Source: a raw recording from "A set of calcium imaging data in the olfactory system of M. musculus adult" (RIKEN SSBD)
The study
In vivo two-photon GCaMP imaging of the adult mouse olfactory system, from sensory neurons to mitral/tufted cells, comparing activity under different nasal airflows and during odors at several dilutions.

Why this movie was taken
It is one of many recordings, in a series on amyl acetate/valeraldehyde mixtures under periodic or continuous airflow. Here the label 'VALaa100000' is read as a valeraldehyde + amyl acetate mixture at 1:100000 (proportions unknown), and 'Con' as continuous airflow instead of sniff pulses; the odor itself may be pulsed. The signal is thought to come from mitral/tufted cells (dendrites in glomeruli, inferred); GCaMP variant not recorded. Both panels show the same 509 x 24 µm strip. Top: gray fluorescence, fixed contrast. Bottom: dF/F against the mean of 41-46 s: black no change, red +30%, yellow +80%, white +150% or more, blue -25%, cyan -50%. 188 frames, 0.106 s apart (each the mean of 3 scans), 41.0-60.8 s of a 315 s recording. Odor times are not recorded; the first of six presentations is inferred at about 48 s from other trials. The display is blurred and not corrected for motion, bleaching or detector offset. The excerpt was not chosen for its content and may be uneventful.

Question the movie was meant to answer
Does fluorescence in this strip change around the inferred odor time under continuous airflow, and if so where, when and in which direction?

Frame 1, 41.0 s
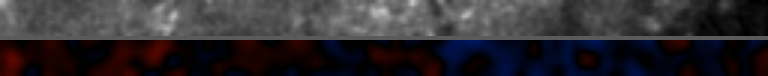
The strip probably crosses several glomeruli in the olfactory bulb, where mitral and tufted cells spread their apical dendritic tufts to receive glutamate from sensory axons. Each glomerulus collects axons from neurons sharing one odorant receptor, while periglomerular and short-axon cells inhibit or shunt that input. When the tufts depolarise, calcium enters and GCaMP brightens, lagging the spikes; inhibition can lower it only if the cells were already active. Sniffing normally delivers odor in pulses, and airflow itself can drive some sensory neurons mechanically, in about half of glomeruli in earlier work [PMC13116878]. Here continuous flow probably removes that rhythm, so the test is whether a very dilute valeraldehyde and amyl acetate mixture can still excite or suppress particular glomeruli.

About 7 s before the inferred odor, the neurons appear to be at ongoing baseline activity. Resting fluorescence is uneven, with brighter patches that may be dense dendrites or strongly expressing cells, and it falls off toward one end, where dF/F will be less reliable. Calcium signal averages about 2% above its 41-46 s mean in the brighter-ended half and about 2% below it in the dimmer-ended half, with local departures mostly within about 10%. This could be spontaneous activity, but small tissue movement or photon noise would look similar in a single frame.

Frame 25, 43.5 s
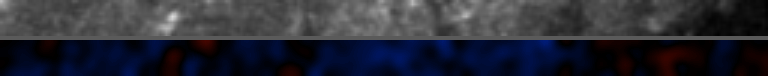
The mitral/tufted dendrites in the bright central patch, probably one glomerulus, lose calcium signal about 5 s before the inferred odor while the tissue on the far-end side of the patch briefly gains it, so separate groups of cells fluctuate spontaneously. Averaged over the patch, the signal dips about 9% at 42.7 s, returns to its mean by 42.9 s, then stays roughly 7-11% low from 43.1 to 43.4 s, with the deepest spots near 20%. By 43.5 s it has partly recovered, while a weaker dip extends into neighbouring tissue on both sides.

At 43.2-43.3 s the tissue on the far-end side rises about 7% across a sharply bounded stretch that ends at the edge of the low patch. Two adjoining territories moving in opposite directions, with bright landmarks holding their positions, favour two glomeruli with their own input over sideways movement, a common focus shift or a shared brightness change. The central drop also implies some ongoing activity, perhaps sustained by airflow, that paused through weaker sensory input or periglomerular inhibition; the movie cannot separate these.

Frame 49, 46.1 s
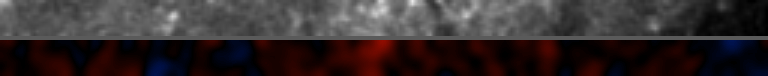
The mitral/tufted dendrites in the central patch keep fluctuating rather than settling after the dip. Averaged over the patch, calcium signal is about 5% low at 44.0 s, 6% above the mean at 44.4 s, 6% low again at 44.8 s, then about 8% up at 45.2 s and, after a brief lull, 14% up at 45.7 s before easing to about 6% by 46.1 s. So the earlier dip now looks like one trough in ongoing activity, not an isolated pause.

At 44.4 s and, more weakly, at 45.2 s the rise stops at the dark gap while tissue just beyond it is slightly below its mean, and the bright landmarks stay put. This supports separate glomeruli with their own input over a shared brightness change. By 45.7 s both sides are up, so the opposition is not fixed; lateral inhibition is possible but unproven. Airflow-driven sensory input, intrinsic bursting or residual breathing-linked movement could each contribute. With the odor inferred about 2 s away, a response must exceed these spontaneous swings or outlast them.

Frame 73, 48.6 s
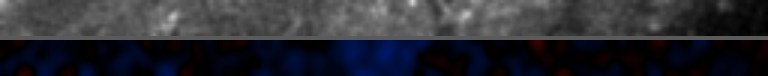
The mitral/tufted dendrites on either side of the dark gap now fluctuate separately, which strengthens the case for two glomeruli with their own input. The central patch makes its largest swing so far, about 21% above its mean at 46.4 s, and both sides are up at 46.5 s, by about 14% and 7%. By 46.9 s the tissue beyond the gap has fallen about 9% below its mean while the central patch stays slightly above its own, and by 47.8 s both are up a few percent.

At 48.2 s the central dendrites lose signal, about 13% below their mean on average, and they remain about 5% low through 48.6 s. This falls near the inferred odor time and could be suppression, perhaps by periglomerular or short-axon cells. However, it resembles the spontaneous trough at 43.1-43.4 s, so it is not yet an odor response. The fall within about 0.3 s is quick for GCaMP decay, so a slight focus shift may contribute. No clear excitation appears.

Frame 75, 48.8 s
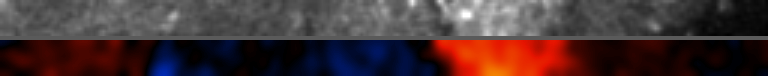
The mitral/tufted dendrites just beyond the dark gap fire together, the first clear excitation in this excerpt. Their calcium signal is about 2% below its mean at 48.7 s and averages about 34% above it one frame later, locally more than 50%; earlier swings there never exceeded about 10%, and even the central patch reached only about 21%. The active zone is about 80 µm wide, matching a single mouse glomerulus, and stops at the gap while landmarks hold position. Such an abrupt, shared rise suggests a synchronous volley from sensory axons carrying one receptor, exciting sister cells together.

The timing fits an odor inferred at about 48 s, but a large spontaneous burst is not excluded until it persists or repeats. The central glomerulus stays about 5% below its mean. Its dip was already present at 48.2 s, so this neighbour's visible activation did not start it, although lateral inhibition could now prolong it. The weak rise at the opposite, brighter end, about 6%, is within earlier flicker.

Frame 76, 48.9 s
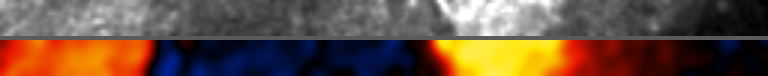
The mitral/tufted cells of a second glomerulus now join in, making this a patterned response across the bulb and more likely an odor response than a local spontaneous burst. In about 0.1 s, dendrites at the far, brighter end go from about 6% to 45% above their mean, while the glomerulus beyond the dark gap climbs to about 83%. The weak rise at that end, which I put within flicker at 48.8 s, was probably the start of this response.

Both active zones are well bounded, and the tissue between them lies about 3-5% below its mean, so neither movement nor excitation spreading sideways explains the pattern well. More likely, sensory axons carrying two different receptors are delivering input almost together. The one-frame lag could reflect lower affinity as odor builds up, or a different mixture component. The two parts of the tissue between them differ: the central patch was already low, whereas the stretch bordering the far-end glomerulus drops to about 5% below its mean only now, as both neighbours fire, so lateral inhibition of its ongoing activity is possible. The rise of about 10% in dim tissue beside the stronger glomerulus fades with distance from it and could be scattered light.

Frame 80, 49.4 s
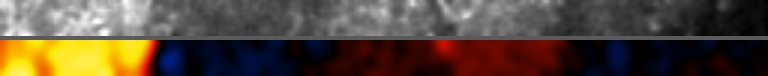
The two glomeruli now part ways: mitral/tufted cells beyond the dark gap have nearly fallen silent after a brief burst, while those at the far, brighter end stay strongly active. The first glomerulus peaks near 88% at 49.0 s, then drops to about 33% at 49.3 s and 12% at 49.4 s. The second, though later to start, overtakes it, peaks at about 111% near 49.2 s, and has eased only to about 79%.

The first glomerulus's loss of over half its signal within about 0.3 s suggests its spiking nearly stopped, leaving calcium clearance. Because the second stays active, simple loss of odor is an unlikely cause; local periglomerular inhibition or falling sensory input is more plausible. The faint rise in dim tissue beside the first glomerulus fades with it, consistent with scattered light.

Tissue bordering the far-end glomerulus falls to about 5-6% below its mean at 49.0-49.2 s and recovers to about 3% below as the bursts ease. The dip is small but follows its neighbours' activity, so lateral inhibition fits. The central patch edges about 5% above its mean, within its earlier spontaneous swings.

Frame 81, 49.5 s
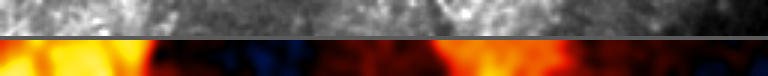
The mitral/tufted cells of the glomerulus beyond the dark gap fire again, jumping in one frame from about 12% to 50% above their mean. The rise fills the same territory with the same edges, so the same sister dendrites are re-recruited together. The fall was therefore a pause between bursts, and any inhibition or loss of input there was temporary.

The two onsets are about 0.6 s apart, close to the 0.6 s artificial-sniff period of companion recordings of the same strip under periodic airflow. Repeated bursting could come from pulsed sensory input, residual breathing, or external tufted cells, which can burst spontaneously in bulb slices [PMC8664379]; one interval cannot distinguish them. The glomerulus at the far, brighter end is in a shallow trough near 76%, down from about 111%, with no upward step yet, so its firing has eased without stopping.

The central patch is about 8% up as its neighbour fires, which weakens the idea that this neighbour inhibits it. The faint rise in adjacent dim tissue returns too, again consistent with scattered light.

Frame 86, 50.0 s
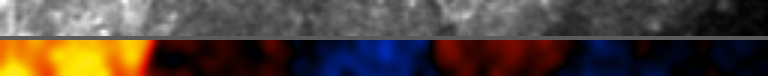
The mitral/tufted cells of the glomerulus beyond the dark gap complete a second burst much like the first. Calcium signal reaches about 80-85% above its mean at 49.6-49.7 s, then falls through about 58% and 27% to 9% by 50.0 s. Bursts about 0.6 s apart and a near-complete fall between them imply spiking that switches on and off.

The glomerulus at the far, brighter end pulses too: it climbs from its trough to about 109% around 49.7-49.8 s and eases to about 65%. It again lags by about 0.1 s, but on a high pedestal, so slower calcium clearance or continued firing probably fills its pauses. Similar timing in both favours a shared rhythm, perhaps residual breathing or pulsed odor delivery, over independent bursting.

The tissue bordering the far-end glomerulus dips about 5-6% a second time at 49.7 s and then rises to about 3% above its mean. Two dips matching two bursts favour inhibition driven by the active glomeruli over chance flicker, though the change is small. The central patch slides from about 8% above its mean to about 9% below, but it is lowest after its neighbour quiets, and spontaneous swings were as large.

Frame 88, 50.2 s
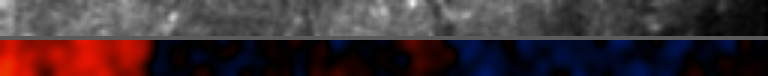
The mitral/tufted cells in both responding glomeruli are now quietening together. Beyond the dark gap, calcium signal slips from about 9% above its mean at 50.0 s to about 3% below by 50.1-50.2 s, lower than in the pause between bursts. At the far, brighter end it drops from about 65% through 42% to 23%, with its sharp boundary in place.

That steep fall argues against slow calcium clearance as the filler of this glomerulus's pause: clearance can evidently be quick, so its cells probably kept firing between the earlier peaks. Now their drive seems to be weakening too, perhaps as odor leaves, sensory neurons adapt or inhibition builds. At the earlier 0.6 s spacing, a third burst should just have begun, so a longer pause is only starting to show.

The central patch returns from about 9% below to near its mean. Relief from lateral inhibition is possible, but this remains within its spontaneous range.

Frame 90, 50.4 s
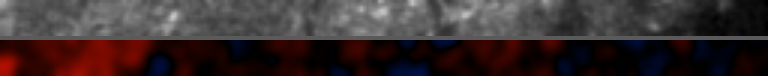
The mitral/tufted cells of both responding glomeruli stay quiet past the moment a third burst was due. At the earlier 0.6 s spacing it should have begun near 50.1 s, yet beyond the dark gap calcium signal only moves from about 3% below its mean to 4% above by 50.4 s, within ordinary flicker. The drive that paced the bursts has therefore stopped, weakened or been delayed by at least 0.3 s.

At the far, brighter end, calcium signal declines more slowly, from about 23% through 17% to 11% above its mean, after the steep fall before 50.2 s. This looks like the tail of calcium clearance after most spiking stopped, though some weak firing could remain. Its uneven loss may reflect different dendrites, but noise is comparable at this level. Neighbouring tissue also rises slightly at 50.4 s; such a broad, small rise could be spontaneous activity or a slight focus shift, and is not a new response. Odor departure, adaptation and inhibition all remain possible.

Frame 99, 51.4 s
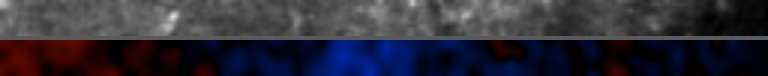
The mitral/tufted cells of both responding glomeruli drift back toward rest without another strong burst. Those beyond the dark gap show one brief rise, averaging about 10% above their mean at 50.5 s and stopping at the gap. It comes about 0.9 s after the second burst, too late for the 0.6 s spacing, and only slightly exceeds earlier swings there; the tissue beside the far-end glomerulus rises about 5% in the same frame. It is therefore weak evidence for a third beat. The signal then varies between about 0 and 8% and is near its mean by 51.3-51.4 s. The lost rhythm would fit odor leaving, adaptation or growing inhibition.

The far-end glomerulus falls from about 9% to 3% by 51.2-51.3 s, then edges up within flicker.

The central glomerulus swings from about 3% above its mean at 51.2 s to 10% below at 51.4 s. Its neighbour is not firing strongly then, so lateral inhibition from it is an unlikely cause. The dip resembles earlier spontaneous troughs, though its wider spread leaves a slight focus shift possible.

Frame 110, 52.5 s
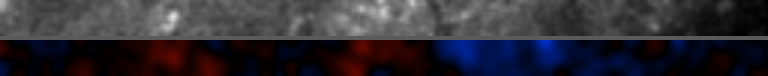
The mitral/tufted cells of the two responding glomeruli are back near rest, while the central glomerulus resumes its ongoing fluctuation. Beyond the dark gap, calcium signal stays within about 6% of its mean until a dip to about 8% below at 52.5 s. The far-end glomerulus fades from about 7% above to its mean by 52.2-52.3 s, so the response has ended without a visible new burst.

The central dendrites are about 3% up at 51.6-51.7 s, 11% down at 52.0 s, then about 9% up at 52.3 s, again stopping at the gap. These swings are no larger than those before the odor, and one trough between two rises does not establish a rhythm. Bright landmarks hold their positions, although one narrow structure dims and sharpens, so slight focus shifts may contribute.

The late dip beyond the gap could be post-response inhibition, but it resembles the pre-odor dip at 46.9 s.

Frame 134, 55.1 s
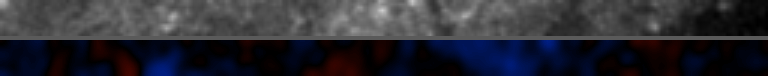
The mitral/tufted cells of the glomerulus beyond the dark gap now sit slightly below their baseline, but whether the bursts caused this is uncertain. Calcium signal there is about 6-9% below its mean at 52.5, 53.0, 53.8, 54.7 and 55.1 s, with a brief rise to about 5% above at 53.3 s and a return to within 3% at 54.2 s. Averaged over these 2.6 s the loss is only about 5%, but it keeps recurring, unlike the single pre-odor dip. Periglomerular inhibition, afterhyperpolarisation or adapted sensory input could each cause it. However, in a companion continuous-airflow recording the same zone sinks by a similar few percent before its odor response, so slow drift in focus or in ongoing activity is an equally good explanation. Uniform bleaching is less likely, because the central glomerulus shows no matching loss.

The central glomerulus keeps fluctuating around its mean, about 12% up at 53.5 s and 14% down at 54.6 s. Its neighbour is low both times, so the two are not simply opposed. The far-end glomerulus stays within about 4% of its mean, so no new odor response appears.

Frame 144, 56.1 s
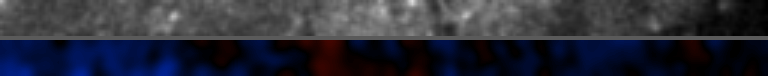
The mitral/tufted cells of the glomerulus beyond the dark gap stay slightly below baseline for most of this second, so the lowered signal has lasted about 3.5 s, with brief breaks. Calcium signal there is roughly 3-10% down from 55.1 to 55.9 s, then within about 2% of its mean at 56.1 s. Earlier returns near 53.3 and 54.2 s did not last, so this may be a brief release rather than recovery.

At 55.3 s the central glomerulus is about 4% up while this neighbour is about 6% down, with the border at the gap, so the two zones do not share one brightness change such as uniform bleaching. Central activity otherwise stays within about 5% of its mean, too small to support a rhythm.

The far-end glomerulus goes from about its mean at 55.5 s to about 7% below by 56.1 s, just beyond its pre-odor range. It could share a delayed after-effect, but a slow focus change would look the same. No new odor response appears.

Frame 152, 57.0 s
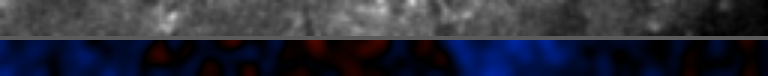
The mitral/tufted cells of the glomerulus beyond the dark gap slip back below baseline, so their return to the mean at 56.1 s was a brief release, not recovery. Calcium signal there dips about 7% at 56.2 s, hovers near its mean from 56.5 to 56.7 s, then falls to about 9% below by 57.0 s. This is a small decrease, from either weaker ongoing drive or slow drift, and gives no sign of renewed odor input.

The central glomerulus rises to about 9% above its mean at 56.5-56.6 s and is back near it by 56.8 s. The rise fills the patch and stops near the gap, as earlier spontaneous rises did, which favours real activity in one glomerulus. Slight focus movement may still contribute.

The far-end glomerulus stays roughly 3-7% below its mean throughout, making its lowered signal more than one-frame flicker; a delayed after-effect or slow drift could explain it.

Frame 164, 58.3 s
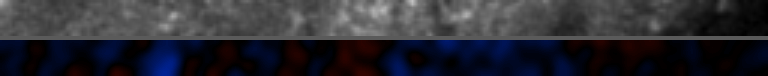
The mitral/tufted cells of the central glomerulus keep swinging on their own, most likely from spontaneous or airflow-sustained activity. Averaged over the patch, calcium signal is about 4% low at 57.2 s, rises about 11% at 57.3 s with its edge at the gap, stays about 7% up until 57.5 s, falls 7-8% below its mean by 57.8-58.0 s and is near it again at 58.2-58.3 s. The narrow bright structure in different tissue fades from 57.4 to 57.7 s, mostly after the central rise has peaked, so focus changes do occur but do not simply drive these swings. The rises do not come at a constant interval.

Beyond the gap, cells remain about 4-11% below baseline, easing to about 4% below by 58.3 s. The far-end glomerulus moves from about 7% below at 57.8 s toward its mean, which favours a temporary after-effect or focus change over bleaching. No new odor response appears.

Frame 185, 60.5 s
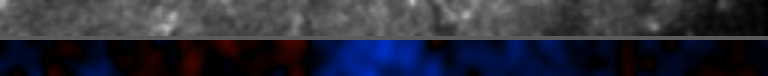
The mitral/tufted cells of the central glomerulus keep fluctuating without a new odor response. Their calcium signal is about 8% above its mean at 58.6 s, 10% up at 59.1 s, 7% below by 59.4 s, 12% up at 60.0 s and about 12% low at 60.5 s. The narrow bright structure is sharp during the rise at 58.6 s but faded during that at 60.0 s, so focus does not explain these swings in any simple way. The rise at 58.6 s and the one at 60.0 s are each mostly confined to one glomerulus, which fits real activity; at 60.1 s the rise spreads weakly toward the far end, where separate activity or a slight focus shift could add to it. Their uneven spacing does not support a fixed rhythm.

Beyond the gap, calcium signal returns near its mean at 59.0 and 59.7 s but is about 4-9% low in between and 6% low at 60.5 s, so any after-effect is now weak and intermittent. The far-end glomerulus varies within about 5% of baseline, arguing against lasting suppression there. The 48.8-50 s bursts thus remain the only clear excitation, probably odor-evoked, though one presentation cannot prove it.

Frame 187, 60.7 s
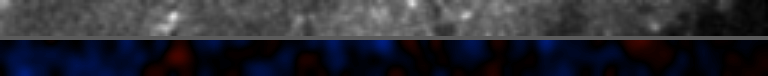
The mitral/tufted cells of the central glomerulus recover from their latest trough, another spontaneous-looking swing with no new odor response. Their calcium signal rises from about 12% below its mean at 60.5 s through 8% below at 60.6 s to about 2% below at 60.7 s. Bright landmarks stay in place, but one in the tissue toward the far end sharpens as the trough fades, so a slight focus shift may contribute.

Beyond the gap, cells go from about 6% low to a mixed pattern near their mean. The far-end glomerulus ends about 4% low, within flicker. Neither responding glomerulus therefore holds a clear after-effect about 11 s after its bursts.

Across this excerpt, two separate glomeruli brightened strongly from about 48.8 s, close to the inferred odor time, while the central one only fluctuated and the tissue beside the far-end glomerulus dipped slightly with each burst. That pattern fits selective receptor input, perhaps with weak lateral inhibition, even under continuous airflow.

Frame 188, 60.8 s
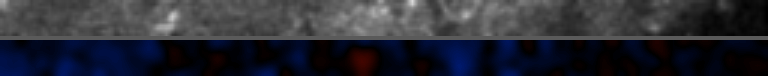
The mitral/tufted cells show no new response in this last 0.1 s, and the strip ends in its ordinary baseline flicker. Calcium signal is up by at most about 8% in one small spot within the central glomerulus, while tissue at and just beyond the dark gap goes from near its mean to roughly 5% below it. Neither change fills a glomerulus with sharp borders, as the bursts from 48.8 s did, so neither suggests shared input to sister dendrites. A slight focus shift or photon noise could produce changes this small.

The far-end glomerulus stays about 5% low, as it was one frame earlier, too weak to count as suppression. The two bursting glomeruli therefore remain the only convincing excitation here. Their selectivity favours an odor response under continuous airflow, and companion recordings of the same strip, with the same two odors at the same dilution, show both glomeruli firing at nearly the same time. The odor time itself is still inferred.

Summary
Sensory axons carrying one odorant receptor converge on each olfactory bulb glomerulus and excite mitral/tufted dendrites, while local interneurons can restrain them; GCaMP reports the resulting calcium. From 41 to 48.7 s the cells, presumed mitral/tufted, showed only ongoing fluctuations, largest in a central, probably glomerular, patch, which averaged between 13% below and 21% above its mean. At 48.8 s dendrites beyond the dark gap brightened together, and by 48.9 s those at the far, brighter end joined. Each filled a bounded territory roughly 80-95 µm wide, as expected if separate receptor inputs drive sister cells. The first peaked at about 88% and 85% (49.0 and 49.6-49.7 s), falling to 12% between; the second reached about 110% twice but stayed above 75% between peaks. Both were near quiet by 50.4 s, apart from a weak rise beyond the gap at 50.5 s. Tissue beside the far-end glomerulus dipped about 5-6% with each burst. The central patch was never strongly excited. Signal beyond the gap then ran about 5% low from 52.5 s, easing slightly toward 60.8 s.

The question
Yes, fluorescence clearly changes near the inferred odor time under continuous airflow: it rises in two separate glomerulus-like zones, beyond the dark gap from 48.8 s and at the far end clearly from 48.9 s. The 48.9 s frame shows both; 41.0 s shows the quiet baseline and 50.4 s the near-return to rest. A much smaller decrease, averaging 3% from 48.8 to 50.0 s, occurs in the tissue bordering the far-end glomerulus; it was lower than any comparable quiet stretch here and recurred in the other continuous-airflow recording, so weak suppression is likely, though an optical cause is not excluded. The central dip began by 48.2 s but resembles pre-odor troughs, and the later lows are weak and could be drift. The same two zones fired at 48.6-49.1 s in three companion recordings of this strip, one continuous and two periodic, with the same odors and dilution. That makes odor a much better explanation than chance, although the odor time is still inferred and there is no blank trial.

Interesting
1. Both glomeruli peaked twice, about 0.6 s apart and nearly in step, despite continuous airflow, and did so again in the other continuous recording. The spacing matches the 0.6 s artificial-sniff period of the periodic recordings, so pulsed odor delivery or residual airflow rhythm is plausible; breathing and external tufted bursting, which occurs in slices [PMC8664379], are alternatives. The two peaks are secure, their pacemaker is not. Record respiration and odor concentration across repeats, then change or silence the airflow rhythm.

2. The far-end glomerulus started about 0.1 s later yet stayed high between peaks, while its neighbour nearly switched off. Receptor affinity, a different mixture component or local inhibition could shape this. The difference is clear and recurs under continuous airflow; its cause is not. Present each odorant alone at several dilutions, imaging sensory axon and mitral/tufted calcium separately.

3. The tissue beside the far-end glomerulus dipped with each burst, while the central patch, also next to a responder, did not. Selective inhibition would fit earlier work in which only about 5% of tested surrounding sites clearly inhibited a given mitral/tufted cell [PMC6367436]. Confidence is moderate because the dip is small. Average many trials, then block GABA receptors. The later 5% loss beyond the gap is less trustworthy: a similar decline preceded odor in the other continuous recording, so test it with motion correction, a calcium-insensitive reference dye and blank trials.

